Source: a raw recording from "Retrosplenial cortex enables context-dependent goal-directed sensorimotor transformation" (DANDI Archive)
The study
Thirsty head-fixed mice learn to lick for water within 1 s of a 3 ms deflection of one whisker, but only during one of two background noises, which alternate every 20 trials; licking after a 10 ms tone is always rewarded. The authors ask how context changes the flow of cortical activity from sensation to movement.

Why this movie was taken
It is one of many sessions, here a calcium-insensitive control (awake mouse PB191, female, P73; marker GFP, line inferred). Brightness changes reflect blood, movement or stray light, not calcium. One panel shows widefield dF/F of left dorsal cortex through the cleared skull; single cells are not resolved. Anterior is right, lateral up, midline along the bottom; the top right corner is outside the brain and can flicker with movement. Grey scale: -1.8% (black) to +4.9% (white), relative to each pixel's 25th percentile in the clip. 200 frames, 0-29.85 s, each averaging 15 raw frames (about 0.15 s); lightly smoothed, enlarged 2x; no haemodynamic, motion or bleaching correction applied here. Raw pixels 27.8 µm. Pink noise (whisker rewarded). Whisker deflections at 2.9, 12.2 and 23.2 s; first licks about 3.8, 13.0 and 24.1 s, all with water. Other movements are not listed.

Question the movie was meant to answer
Without a calcium indicator, does brightness change around whisker stimuli and licking, and if so where and when?

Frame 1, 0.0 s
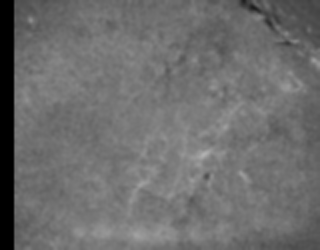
The system is the left dorsal cortex of an awake mouse, a sheet of neurons and glia fed by a branching network of surface arteries and veins. A whisker deflection normally excites whisker somatosensory cortex through brainstem and thalamus, and activity can then reach frontal motor areas that help drive licking. Active tissue also recruits blood: arterioles dilate within about a second, and the added haemoglobin absorbs both excitation light and GFP emission. Because GFP does not report calcium, this animal shows how much signal blood and movement alone could add around whisker stimuli and rewarded licks.

The first whisker deflection is still 2.9 s away, so the cortex is in a pre-stimulus state, though not necessarily at rest, since other movements are not listed. Most of the tissue is fairly even, roughly 1% above its low reference, with no distinct sensory or motor focus. Thin, branching bright lines in medial central-to-frontal cortex follow a vessel-like pattern, and a brighter band lies near the midline, where large veins run. Those vessels probably hold less absorbing blood now than at their darker times, although a slight brain shift could also produce such edges. The paired dark and bright edges at the anterolateral border favour some displacement there.

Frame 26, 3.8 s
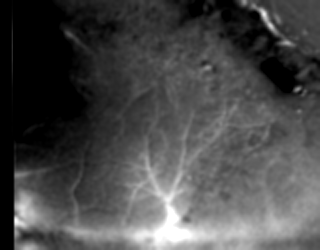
The cortex and its blood supply are disturbed strongly in the half-second before the first lick, mostly by mechanical forces in my reading. Surface vessels in medial central cortex brighten slowly before the whisker deflection, as arteries losing blood would. The anterolateral border also flips from dark to bright at 2.6-2.7 s but is dark again by 3.0 s, so the animal probably moved briefly beforehand and then settled. Just after the deflection no distinct sensory spot appears, only a mild, broad dimming of posterior and lateral cortex.

At 3.3 s, 0.4 s after the deflection and 0.5 s before the listed lick, a tree converging on the midline, probably a vein draining into the sagittal sinus, abruptly shines, although its trunk was dark at 1.8 s. It probably lost absorbing blood as the brain shifted or venous pressure changed; in running mice, large midline draining veins also lose haemoglobin early in movement (PMC11931294). Posterolateral cortex and the anterolateral margin instead fall, and by 3.6 s posterolateral cortex is below the scale. Arteriolar dilation could add to that darkening near whisker cortex, but its speed, and its pairing with the opposite margin, favour displacement or tilt. None of this is calcium: GFP cannot report it.

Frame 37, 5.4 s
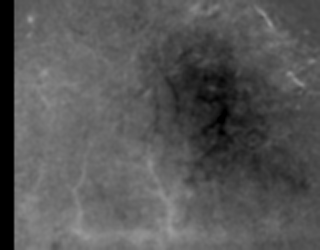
The cortex recovers from the movement disturbance, then probably begins a slower blood response in lateral central-to-frontal tissue. Posterolateral cortex leaves the bottom of the scale mostly between 4.2 and 4.7 s, while the anterolateral margin recovers and the midline venous trunk loses much of its brightness. Such a rapid, joint reversal supports displacement or a pressure change over arteriolar dilation, which usually outlasts this. Posterior cortex overshoots: the approximate whisker area, about 0.7% below reference at 3.8 s, reaches about 2.3% above it at 4.8 s, but as part of a broad rise without a focus.

A new dark patch then appears by 5.1 s and deepens by 5.4 s, about 1.6 s after the first lick. Within it, branching vessels that shone at 4.3 s turn darkest, as expected if they fill with absorbing blood and the surrounding capillary bed follows. The delay fits neurovascular coupling, in which active neurons and astrocytes make arterioles dilate. By approximate atlas position the patch is centred between tongue/jaw sensory and motor cortex, so orofacial activity during licking and drinking is a plausible driver, though renewed movement or systemic blood changes could contribute. GFP alone can thus show a localized, post-lick decrease.

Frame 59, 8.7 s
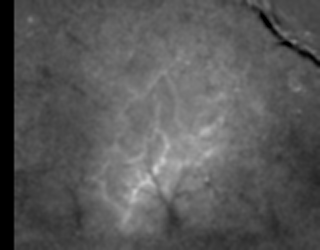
Blood volume probably falls in medial central cortex after the post-lick darkening ends. That dark patch deepens until about 6.0 s, then mostly clears by 6.5 s. Such an abrupt end, with much of the field brightening and the anterolateral border flipping from dark to bright, suggests that movement or a pressure change added to any arteriolar dilation, so my earlier neurovascular reading needs that caution.

From about 7.0 s, a branching network and the tissue around it brighten gradually to 8.7 s. This slow, vessel-centred rise fits arteries constricting and holding less absorbing blood, as in a rebound after dilation or spontaneous vasomotion. The midline trunk and a more posterior medial vessel go the opposite way, from bright to dark, as expected if they are veins refilling. The border is again strongly dark at 8.7 s, so displacement may sharpen these edges. No whisker stimulus falls in this interval: GFP brightness can rise by a few percent without one.

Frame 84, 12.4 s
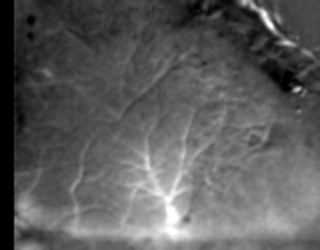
The brain and its draining veins are disturbed twice, probably by unlisted body or facial movement, and the second disturbance begins before the whisker deflection. Until about 9.5 s the branching vessels keep brightening, which supports the proposed slow arterial constriction. The anterolateral border then flips from dark to bright, and the venous tree flashes for about one frame: its trunk jumps to about 4% above reference at 9.8 s and halves by 9.9 s. No stimulus or first lick is listed there, so movement alone can squeeze or shift these veins. The medial bright patch fades through 11.1 s, perhaps as its vessels refill, while a patch of lateral central cortex darkens around 10.2 s and then lightens.

From 11.3 s the field brightens, and by 12.0 s the venous trunk is back near 4% and the anterolateral margin has begun to darken. The deflection at 12.2 s cannot have started this; a spontaneous or preparatory movement is likelier. By 12.4 s the trunk has gained little more, but the anterolateral margin and posterolateral cortex are dropping, so a stimulus-linked movement may have reinforced it. No distinct whisker spot appears. The pattern resembles 3.8 s but starts about 1 s before the first lick, so tongue contact with the spout is not required.

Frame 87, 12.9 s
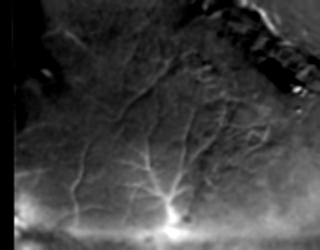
The cortex and its vessels keep deforming in the run-up to the lick, and blood may be starting to add to the change. Posterolateral cortex drops below the scale within about 0.3 s, spreading inward from its outer edge, then holds to 12.9 s; the anterolateral margin darkens further while the midline band and posteromedial corner stay bright. That medial-to-lateral gradient fits brain tilt or displacement better than a whisker response, which should form a focus inside the tissue. The draining veins stay bright as tissue around them dims, so they probably still hold less blood than usual.

In central-to-frontal cortex, dark patches and strands sharpen beside the venous branches from 12.6 s. They could be arterioles beginning to dilate, since 0.4-0.7 s after the deflection is early but possible, or edges from movement. The 3.8 s pattern thus recurs at a similar post-stimulus delay, without calcium, and before the listed lick at 13.0 s.

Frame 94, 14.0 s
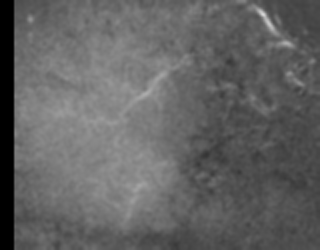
The cortex and its veins recover from the mechanical disturbance, leaving a darker anterior half that may reflect blood filling. The disturbance outlasts the first lick: at 13.2 s posterolateral cortex is still below the scale, the venous trunk shines again and the midline band is at its brightest for this disturbance. Release then takes about half a second. Posterolateral tissue recovers by 13.7 s and the anterolateral margin by 14.0 s, while the venous tree fades, turns dark at 13.8 s and nearly vanishes by 14.0 s. That brief reversal fits veins refilling as pressure drops, or the brain sliding back past its usual position.

Dark patches in central-to-frontal cortex persist after the other disturbance has cleared, which favours a blood contribution over movement edges alone. This resembles the darkening after the first lick, perhaps from arterioles dilating around orofacial activity, though residual tilt remains possible. Posterior cortex overshoots again: the approximate whisker area climbs from about 1% below reference at 12.9 s to nearly 2% above it, but broadly, with no distinct whisker focus 1.8 s after the deflection.

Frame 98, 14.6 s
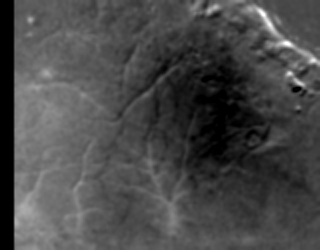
A blood-volume increase after the lick probably recurs in lateral central-to-frontal cortex, on top of renewed brain or pressure movement. The dark patch deepens from 14.3 s and its core reaches the bottom of the scale by 14.6 s, about 1.6 s after the first lick, the same delay as at 5.4 s. Repetition across two rewarded licks strengthens a link to licking or drinking, with arterioles dilating around orofacial activity as one candidate. Thin branches behind the patch also turn dark, as filling arteries would.

Mechanics clearly contribute. The venous tree reappears within one frame at 14.1 s, before the main darkening, then partly fades, while the anterolateral border stays bright. The long oblique vessel goes from bright to a paired dark and bright edge, which indicates a lateral shift of the vessel more than filling. The patch's fall within about 0.3 s, with milder dimming across the field, is fast for dilation alone.

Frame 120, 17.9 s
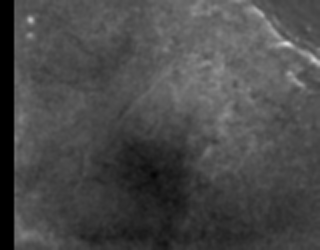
Blood volume probably rises in medial central cortex as the lateral patch ends. By 15.2 s a branching vessel tree turns black next to the still-bright venous trunk, and the dark tissue spreads toward the midline. These opposite changes suggest dilating arteries beside a vein holding less blood. The lateral patch then largely clears by 15.6 s, about 2.6 s after the first lick and close to its earlier timing, while the medial vessels stay dark.

Paired vessel edges sharpen at 16.2 s and mostly vanish by 17.2 s, so the brain probably shifts and then settles. A diffuse medial dark patch remains at 17.9 s, with few edges. This favours blood filling the capillary bed over displacement, though vessels draining to the midline could contribute. After the first lick, medial cortex brightened at a similar delay, so this slow change does not simply repeat with licking; vasomotion or unlisted movement may set its sign.

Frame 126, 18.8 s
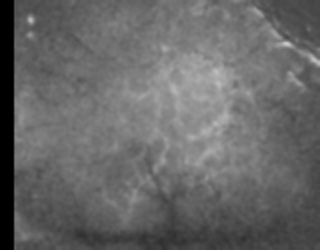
Medial central cortex now loses blood volume, probably as its arteries constrict, while its draining veins stay full for longer. The diffuse dark patch lightens steadily from 17.9 s and is largely gone by 18.8 s. As the capillary-bed darkening lifts, a venous tree stands out within it, becoming most distinct at 18.5 s together with the midline band and a more posterior medial vessel, then fading by 18.8 s. Thin, winding branches beside it, and others further lateral and anterior, brighten from about 18.3 s, as expected of arteries holding less absorbing blood.

This reverses the dark-artery, bright-vein arrangement of 15.2 s and resembles 7.0-8.7 s. The anterolateral border barely changes, so displacement is a weaker explanation here, though a systemic pressure change remains possible. The brightening starts about 5 s after the first lick, later than the roughly 3 s seen before, so spontaneous vasomotion remains as plausible as a timed post-lick rebound. No whisker stimulus falls in this interval.

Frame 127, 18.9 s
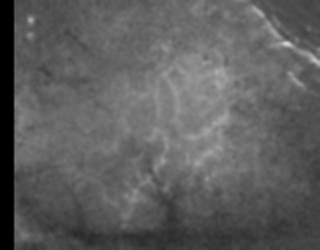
Medial and central cortex stay in the same low-blood state, probably with the surface arteries still constricted. Only one frame has passed, and the change is small. The thin, winding branches keep their brightness and look more continuous. Two roughly parallel branches in central cortex become traceable, too far apart to be the two edges of one vessel.

The tissue between them dims slightly, so part of this gain in clarity is lower background rather than further vessel brightening. That could mean the capillary bed is starting to refill before the arteries do. However, a single-frame difference could also come from pulse, breathing or a tiny brain shift, and the faint dark strands that sharpen in posterolateral cortex favour a slight shift.

The venous trunk and midline band remain dark, so the fading I noted at 18.8 s was only partial: these veins probably still hold extra blood. No whisker stimulus is near, so this vessel contrast needs neither stimulus nor calcium.

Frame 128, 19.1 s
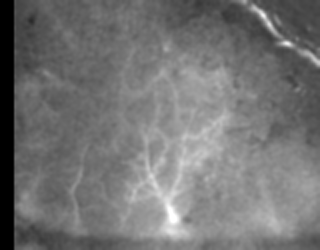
The draining veins abruptly lose absorbing blood, probably because a body movement squeezes or shifts the brain. Within one frame (about 0.15 s) the medial venous trunk flips from dark to strongly bright, its two main tributaries become traceable, and the more posterior medial vessel brightens too. The thin, winding branches stay bright in nearly the same places, which supports their being arteries with thicker, less compressible walls and argues against a large sideways shift. Brain surface pressed against the skull would flatten soft-walled veins first.

Some displacement also occurs: fine strands in posterolateral cortex and beside the anterolateral border reverse contrast, and a dark edge appears beside the trunk. The broad medial and frontal brightening could reflect expelled blood or tilt.

This resembles the venous pattern at 3.8 and 12.4 s, but without the posterolateral blackout, and about 4 s before the next whisker deflection. Unlisted movement can thus probably produce it without a whisker stimulus.

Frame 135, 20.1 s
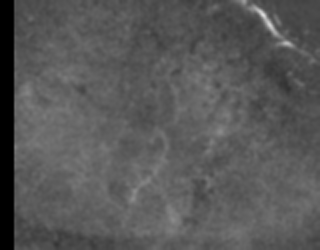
The cortex passes through a complete mechanical disturbance with no whisker stimulus, and its veins then refill. Up to 19.5 s the draining tree and midline band brighten further, while the anterolateral margin and the posterolateral corner drop below the scale. The blackout I called absent at 19.1 s was thus only delayed, and is smaller than before. Paired bright and dark edges along the long oblique vessel show that the brain also shifts, so squeezed veins cannot explain everything.

Release begins by 19.8 s and ends abruptly between 20.0 and 20.1 s, when most venous branches and edges vanish together. Arteriolar tone rarely changes that fast. One winding branch stays bright throughout, which supports a constricted artery whose slower state outlasts the movement, although medial and frontal tissue is now dimmer, perhaps as capillaries refill.

The pattern of 3.8 and 12.4 s therefore needs neither whisker deflection nor calcium; an unlisted body movement or spontaneous lick probably drives it.

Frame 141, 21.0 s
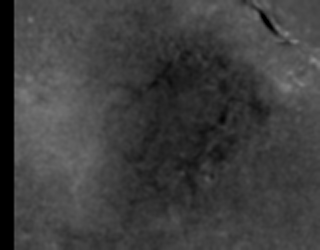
Blood volume probably rises across lateral and central-to-frontal cortex, in a shallower, more medially spread version of the dark patch of 5.4 and 14.6 s. The field brightens mildly to 20.4 s, and the winding branch I read as a constricted artery fades, losing its distinct brightness by 20.6 s. Thin frontal vessels then turn dark, and tissue around them darkens steadily to 21.0 s while posterior cortex stays brighter. That vessel-then-tissue order fits arteries dilating and the capillary bed filling.

Displacement also contributes: the anterolateral border flips from bright to dark by 20.4 s, before the main darkening, and the adjacent margin brightens as the patch dims.

The patch comes about 1.5-2 s after the unlisted disturbance began at 19.1 s, a delay broadly like the earlier ones, but its lateral part falls only to about 0.7% below reference, well short of the scale bottom reached after both licks. I therefore tied the patch too closely to the rewarded first lick: movement or arousal may suffice, though licking, if unlisted here, could still drive or deepen it. Neither a whisker deflection nor calcium is needed.

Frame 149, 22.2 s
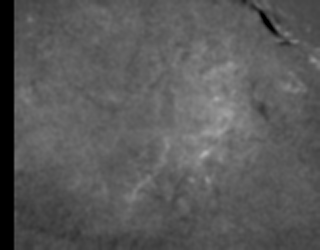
Blood volume probably falls in lateral and central-to-frontal cortex as dilated arteries narrow again, then drops below its earlier level. The dark patch holds to 21.1 s, lightens across its whole extent by 21.8 s, and its frontal part becomes brighter than its surroundings by 22.1-22.2 s. Frontal strands that were darkest at 21.0 s give way to bright segments, and a winding medial branch brightens by 22.2 s, as expected of arteries holding less absorbing blood. One anterior vessel remains dark, so the reversal is uneven.

The anterolateral border stays dark throughout, unlike at 6.5 s, so this patch can end without an obvious brain shift, which strengthens the vascular reading. A gradual pressure change remains possible, and the darker posteromedial corner at 22.1-22.2 s could reflect venous refilling or slight tilt.

The patch clears about 2.5 s after the 19.1 s disturbance, close to its earlier post-lick timing. Its lateral part climbs by more than 2% in about a second with no stimulus or first lick listed, so blood alone can probably produce a rise as large as many calcium signals.

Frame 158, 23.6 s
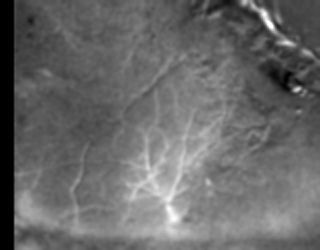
The draining veins lose absorbing blood again just after the third whisker deflection, probably because a triggered or preparatory movement squeezes and shifts the brain. Up to about 22.7 s the winding medial branch brightens, as a constricting artery would, and then holds, while nearby veins stay faintly dark. Frontal brightness peaks near 22.6 s and then eases, so the deflection meets a slightly falling baseline there.

By 23.4 s, about 0.2 s after the deflection, the venous tree and the more posterior medial vessel turn bright and the anterolateral border flips from dark to bright. By 23.6 s the venous trunk and midline band shine strongly and the anterolateral margin darkens. The artery keeps its own course across the venous tree, which helps separate the two networks.

This onset precedes the first lick by about 0.7 s and is too fast for arteriolar dilation. Unlike at 12.0 s, the veins were quiet until the deflection, so a reaction to it is likelier here. No whisker focus appears: the approximate whisker area changes together with its surroundings. A deflection-linked movement can therefore mimic a fast, stimulus-timed response without calcium.

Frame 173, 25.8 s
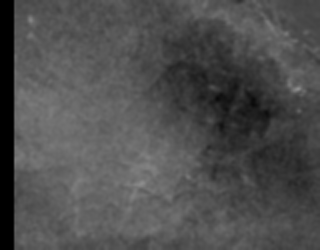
The cortex finishes its third stimulus-timed mechanical disturbance, then blood volume probably rises again in lateral central-to-frontal cortex while the veins stay unsettled. At 23.7 s, 0.5 s after the deflection and 0.4 s before the first listed lick, posterolateral cortex drops to the bottom of the scale within about one frame, as the venous trunk and midline band reach full brightness. Both hold through 24.4 s and most of the disturbance releases by 24.8-24.9 s. That joint onset and release again fits brain displacement with squeezed veins. Posterior cortex then overshoots to about 2% above reference by 25.1 s, as after the earlier deflections.

The anterior half is only mildly dimmer at 25.1 s. By 25.5 s a dark patch forms around a thin, dark vessel, and the tissue deepens and spreads by 25.8 s, about 1.7 s after the lick. The venous tree brightens again at 25.7 s and fades within a frame while the patch keeps darkening, so movement overlaps the patch but does not follow its course; arteriolar and capillary filling remains likelier than tilt. Medial winding branches fade too, perhaps as arteries relax.

The patch has now followed all three rewarded licks, but its appearance after 19.1 s still favours movement or arousal over reward alone.

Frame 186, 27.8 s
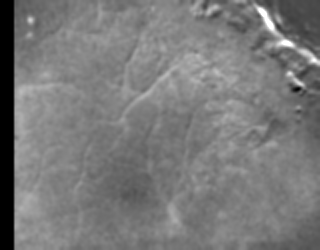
The brain moves again about 2 s after the third first lick, while blood volume rises and then falls over most of the cortex. From 26.0 s the venous trunk turns bright and flickers until 26.6 s while the anterolateral border sharpens, probably from an unlisted movement or continued licking. The lateral patch persists, and by 26.7 s the dimming has spread across posterior and medial cortex. The broad spread suggests a systemic blood change, perhaps from arousal, though tilt could contribute.

By 27.2 s vessels throughout the cortex carry paired dark and bright edges, arteries and veins alike. Such widespread relief means that the tissue slides sideways; selective filling or squeezing of one vessel type would not produce it.

The edges weaken by 27.8 s as nearly all the cortex brightens, and the patch disappears. The border stays bright, so some displacement remains, but falling blood volume probably explains much of the smooth brightening. A small medial patch stays dark, perhaps from blood beginning to refill local vessels. The lateral patch ends over 3 s after the lick, later than before, so its duration is not fixed to licking onset.

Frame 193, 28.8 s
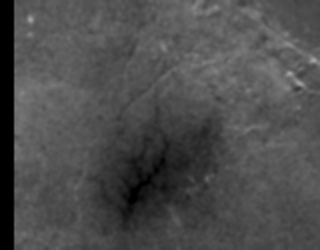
Blood probably fills a medial central artery and then the tissue around it, just after another brief mechanical disturbance. From 27.9 to 28.2 s the draining veins brighten down to their midline trunk while the anterolateral border stays sharply edged, about 5 s after the last whisker deflection, so an unlisted movement probably squeezes or shifts them again. By 28.5 s most of the venous tree and border contrast is gone, and a branching vessel has turned dark across the veins' former course.

Over the next 0.3 s this vessel darkens and more branches appear, while the surrounding tissue dims more broadly, toward central-frontal cortex. It has no matching bright edge and the border is quieting, which favours dilation and capillary filling over displacement. The abrupt onset may partly be unmasking as the movement ends, and field-wide dimming suggests a systemic contribution.

The small dark patch at 27.8 s marks this vessel's base, so it was probably early arterial filling, not only capillaries. The arrangement resembles 15.2 s, but comes over 4 s after the first lick, so it is not fixed to lick onset.

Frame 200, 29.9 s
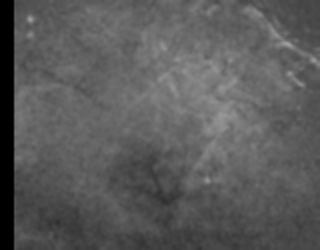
Blood probably passes from arteries through the capillary bed into draining veins of medial central cortex, then blood volume falls. The dark artery thickens and its surrounding tissue darkens until 28.9 s, then both lighten. By 29.4 s the artery's distal branches are fading while a different dark tree emerges, converging on the midline further forward. This tree dominates by 29.6 s, and its trunk, faintly bright at 28.8 s, is probably the vein seen before. By 29.9 s only a weak remnant remains, and lateral and central-frontal tissue is brighter.

This artery-tissue-vein order echoes 15.2-18.5 s and supports dilation followed by venous filling, but runs much faster. Veins refilling after the 28.2 s squeeze, or a pressure change, could therefore contribute. The border changes little, so displacement explains less; posteromedial darkening may be venous pooling or tilt.

The clip ends 6.7 s after the last deflection. Blood and movement thus change GFP brightness around whisker stimuli and licks, but also well away from them, without any calcium signal.

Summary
Dorsal cortex sits beneath surface arteries and veins whose haemoglobin absorbs excitation and emitted light, so GFP brightness follows blood and movement here, not calcium. Two kinds of change recur.

In the fast one, the midline-draining veins brighten while posterolateral cortex and the anterolateral margin darken. It appears around 3.3-4.5 s and 23.4-24.8 s, just after whisker deflections; around 12.0-13.7 s, with the veins already bright before the deflection; and around 19.1-20.0 s without one. Briefer venous brightening comes at 9.8, 14.1 and 28.1 s. Abrupt onset and release fit brain displacement with squeezed veins, probably driven by body or facial movement. As it releases, posterior cortex overshoots.

In the slower one, lateral central-to-frontal cortex, near the approximate tongue/jaw areas, darkens at about 5.1-6.5, 14.3-15.6, 20.6-21.8 (weaker) and 25.5-27.2 s, usually around dark vessels. Arteriolar dilation and capillary filling are likely, with some displacement.

Between these, medial arteries probably constrict (7.0-9.5 and 18.3-18.9 s) and dilate (15.2 and 28.5 s), sometimes opposite in contrast to nearby veins. By 29.9 s only a weak dark venous remnant persists.

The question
Yes, brightness changes without a calcium indicator, but the movie answers only partly because it cannot assign causes. Around each deflection, and before the first lick, the midline veins brighten and the posterolateral and anterolateral edges darken (3.6, 12.8 and 23.9 s). The approximate whisker area dips below reference, by 0.3-1.0%, then rebounds to about 2% above it roughly 2 s after each deflection, but with the surrounding cortex; I saw no distinct whisker focus, though a small one could be hidden. About 1.6 s after each first lick, lateral central-to-frontal cortex is dark (5.4, 14.6, 25.8 s).

Both patterns recur after 19.1 s without a deflection, and the second venous brightening precedes its deflection, so neither is specific to the stimulus. In another session of this mouse, a whisker deflection without a lick response and two tones were also followed by both. Three rewarded trials in one mouse, without movement records, cannot separate stimulus, movement, licking and reward, or compare contexts.

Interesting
1. The draining veins brighten within one or two frames, while a winding, probably arterial branch keeps its contrast (19.1 s). Movement may raise intracranial pressure and empty soft-walled veins; in running mice, large draining veins lose haemoglobin early (PMC11931294), and licking and chewing move the brain (PMC12119086). I am moderately sure; focus shift is an alternative. Pressure recording, abdominal and jaw electromyography and motion tracking would test it.

2. The lateral dark patch follows an unlisted disturbance, more weakly, as well as rewarded licks. It could be a blood response to orofacial movement or arousal. I am moderately sure of the blood component and unsure of its driver. Face video, pupil size, haemoglobin-absorption imaging, and licks without water would separate these.

3. Medial arteries and veins often have opposite contrast (18.9 s), and darkness seems to pass from artery to tissue to vein (28.5-29.6 s). This could be vasomotion followed by venous filling. I am only tentatively sure, because pressure changes intrude. Two-photon vessel diameters and flow direction during quiet rest would test it.

